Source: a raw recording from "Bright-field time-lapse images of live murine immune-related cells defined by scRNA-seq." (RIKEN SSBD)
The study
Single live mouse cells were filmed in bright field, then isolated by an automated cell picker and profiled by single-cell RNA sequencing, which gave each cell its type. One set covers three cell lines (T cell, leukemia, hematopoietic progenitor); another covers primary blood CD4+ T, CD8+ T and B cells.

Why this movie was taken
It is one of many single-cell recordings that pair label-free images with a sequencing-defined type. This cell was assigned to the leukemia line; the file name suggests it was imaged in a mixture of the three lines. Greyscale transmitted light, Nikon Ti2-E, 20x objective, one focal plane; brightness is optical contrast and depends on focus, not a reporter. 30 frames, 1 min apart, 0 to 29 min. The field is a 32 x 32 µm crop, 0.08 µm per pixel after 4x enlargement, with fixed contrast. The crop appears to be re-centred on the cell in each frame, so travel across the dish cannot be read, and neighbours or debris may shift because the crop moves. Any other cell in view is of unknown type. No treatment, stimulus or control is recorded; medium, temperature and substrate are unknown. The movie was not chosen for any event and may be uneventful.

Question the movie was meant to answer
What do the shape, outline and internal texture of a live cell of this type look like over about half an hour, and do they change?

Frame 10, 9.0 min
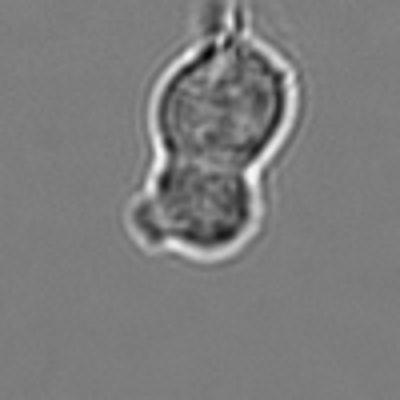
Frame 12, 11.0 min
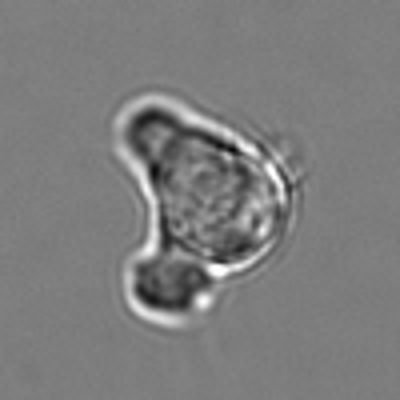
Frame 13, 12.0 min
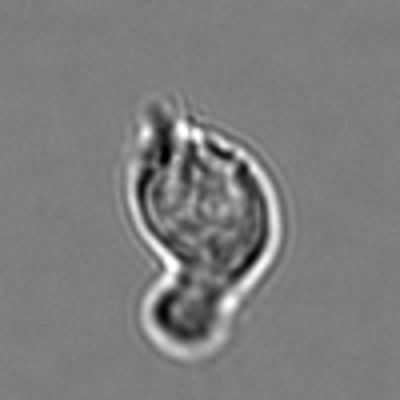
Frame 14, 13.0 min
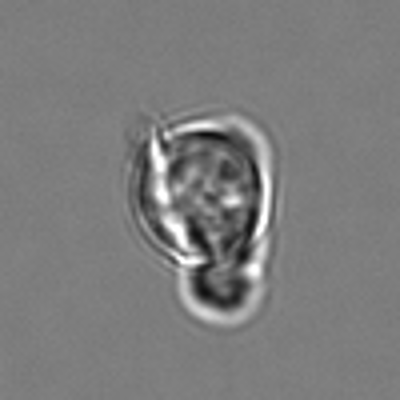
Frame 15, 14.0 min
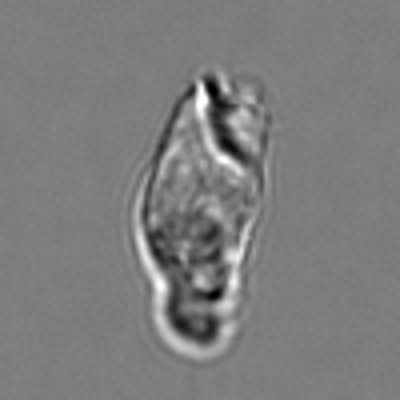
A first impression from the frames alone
The rear lobe seems to lose resolvable granules while the neck is tight and to refill when it opens. Seen: the rear end is coarsely granular at 4-8 min and mottled at 9 min. From 10 to 13 min the necked lobe is dark and nearly uniform, while the body ahead of it is granular at 11-12 min. At 14 min the neck loosens, and granules with a rounded body about 2 µm across sit at the opening. By 15 min the rear arm is full of granules. This qualifies the summary's claim that the rear stayed granule-packed from 4 to 20 min. Inference: a contractile neck may act as a gate, pushing organelles forward when closed and letting them slide back when open, so the mechanical rear and the organelle cluster can separate for minutes. A rounder, thicker lobe lying out of focus could also hide its granules.

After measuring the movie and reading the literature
Shrinking rear lobe looks smoother for minutes
In one crawling mouse leukemia cell, the grainy texture of the rear lobe faded by about a third for a few minutes while the lobe rounded up and shrank, but it never vanished and no gating of organelles by the neck could be shown.

The decisive test, following labelled organelles through the neck in 3D, cannot be run on this movie. What follows concerns texture in one necking episode of one cell.

This leukemia cell has a granular rear at 4-8 min, rounds off a small dark lobe behind a neck at 9-13 min, and draws it into a tapering arm from 14 min. The first reader proposed that the lobe loses its granules while the neck is tight and refills when it opens.

The fading is real but partial. Compared at the same distance from the bright edge, with outlines redrawn 60 times, rear texture falls from 5.56 at 8 min to 3.72 at 11 min, a third, against noise near 0.5. Blobs stay visible. The granular rear at 4 min scores 4.59, within the range of the lobe at 9-13 min, and a coarser measure shows no drop.

The recovery does not follow the gate. Texture already rises at 12-13 min with the neck present. At 14 min the grains are at the neck (7.11), while the distal lobe scores 4.54; the distal arm recovers at 15-16 min (5.21, 6.11), from few pixels. The neck is about 5-6 um between halo peaks at 10-13 min, and the arm at 16-17 min is no wider; only 15 min has a wider proximal arm, 7.4 um. A gap of several micrometres should not sieve such grains, although a mesh across it cannot be excluded (inference).

What changes most is the lobe: drawn area falls from 33 to 12 um2. Its rim darkens and its halo is wider than the body's, and a 0.16 um blur lowers the granular rear of 8 min to 4.40. Shrinkage with slight defocus is therefore the likeliest account. Two results go against it: the dip survives rim matching, and halo and rim remain strong at 14-16 min when grain is clearer. Some granular cytoplasm may have moved forward; body texture is higher at 11-13 min, but folds confuse this.

Of five other movies, one cell, of the progenitor line, has a necked lobe. It is most granular at what looks like its tightest neck and smoother a minute earlier. It does not repeat the sequence.

The record has no text on this, and no paper was found. Nearest is PMC8184920, where lysosomes lie in body and rear as dendritic cell uropods contract. What is left as new is a short texture dip in one cell; its cause is untested.

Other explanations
1) Real partial displacement of granular cytoplasm forward as the rear contracts, without a gate, about 30%. For: dip survives rim matching; lobe area falls and body texture is higher at 11-13 min (5.95, 6.85, 8.48) than at 8 min (4.35); grains lie at the neck at 14 min. Against: body texture was also 5.05-5.76 at 5-7 min and is affected by folds; no granule can be followed. 2) Contractile neck gating organelles, about 7%. For: rough coincidence of lowest texture with the necked phase and grains at the opening at 14 min. Against: neck about 5-6 um between halo peaks (about 4.5 um inside, inferred), wider than the grains and the 2 um body; texture rises at 12-13 min while the neck persists; arm no wider at 16-17 min; plate4_24 does not follow neck tightness. A dense cortical mesh across the neck is untested. 3) Imaging or processing alone, about 3%: averaging is excluded by the record (no frames averaged or dropped), contrast is fixed, and the dip exceeds noise and redraw error; but single-plane defocus belongs to the best explanation and could have produced the dip. 4x enlargement from 0.32 um pixels smooths all frames alike and cannot make a timed dip.

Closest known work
Nearest: PMC8184920 (opened, passages): in migrating dendritic cells the body is pushed forward by uropod contraction, and in that phase lysosomes lie in both cell body and rear. Same: organelles in a contracting rear. Differs: labelled lysosomes in collagen; no neck gate in the passages read. Left as new: only a brief unlabelled texture dip in one leukemia cell. PMC13503823 (opened, passages): endo-lysosomes accumulate at the uropod of migrating T cells and vesicles labelled by chemokine keep their position up to 5 min; suggests stable retention. PMC11094012 (opened, passages): review; T cell mitochondria at the rear; no gate in passages read. PMC7010256 (opened, passages): CLL cells form uropods; no organelle dynamics in passages read.

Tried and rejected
Automatic interior segmentation from the halo failed in most frames because the halo is broken, so outlines were drawn by hand and later jittered. Coarser bandpass SD showed no drop, being rim-dominated in small lobes. Whole-lobe polynomial residuals were rim-dominated. The unmatched disc measure overstated the dip (42%) and the 14 min jump (8.75), replaced by matched distance (33%; 5.93). A minimum-width neck search gave 3.16 um at 14 min, probably a false edge, replaced by width profiles along the axis, still uncertain near folds. Counting granules across the neck was not attempted: at 1 min and 0.32 um native pixels none can be followed.

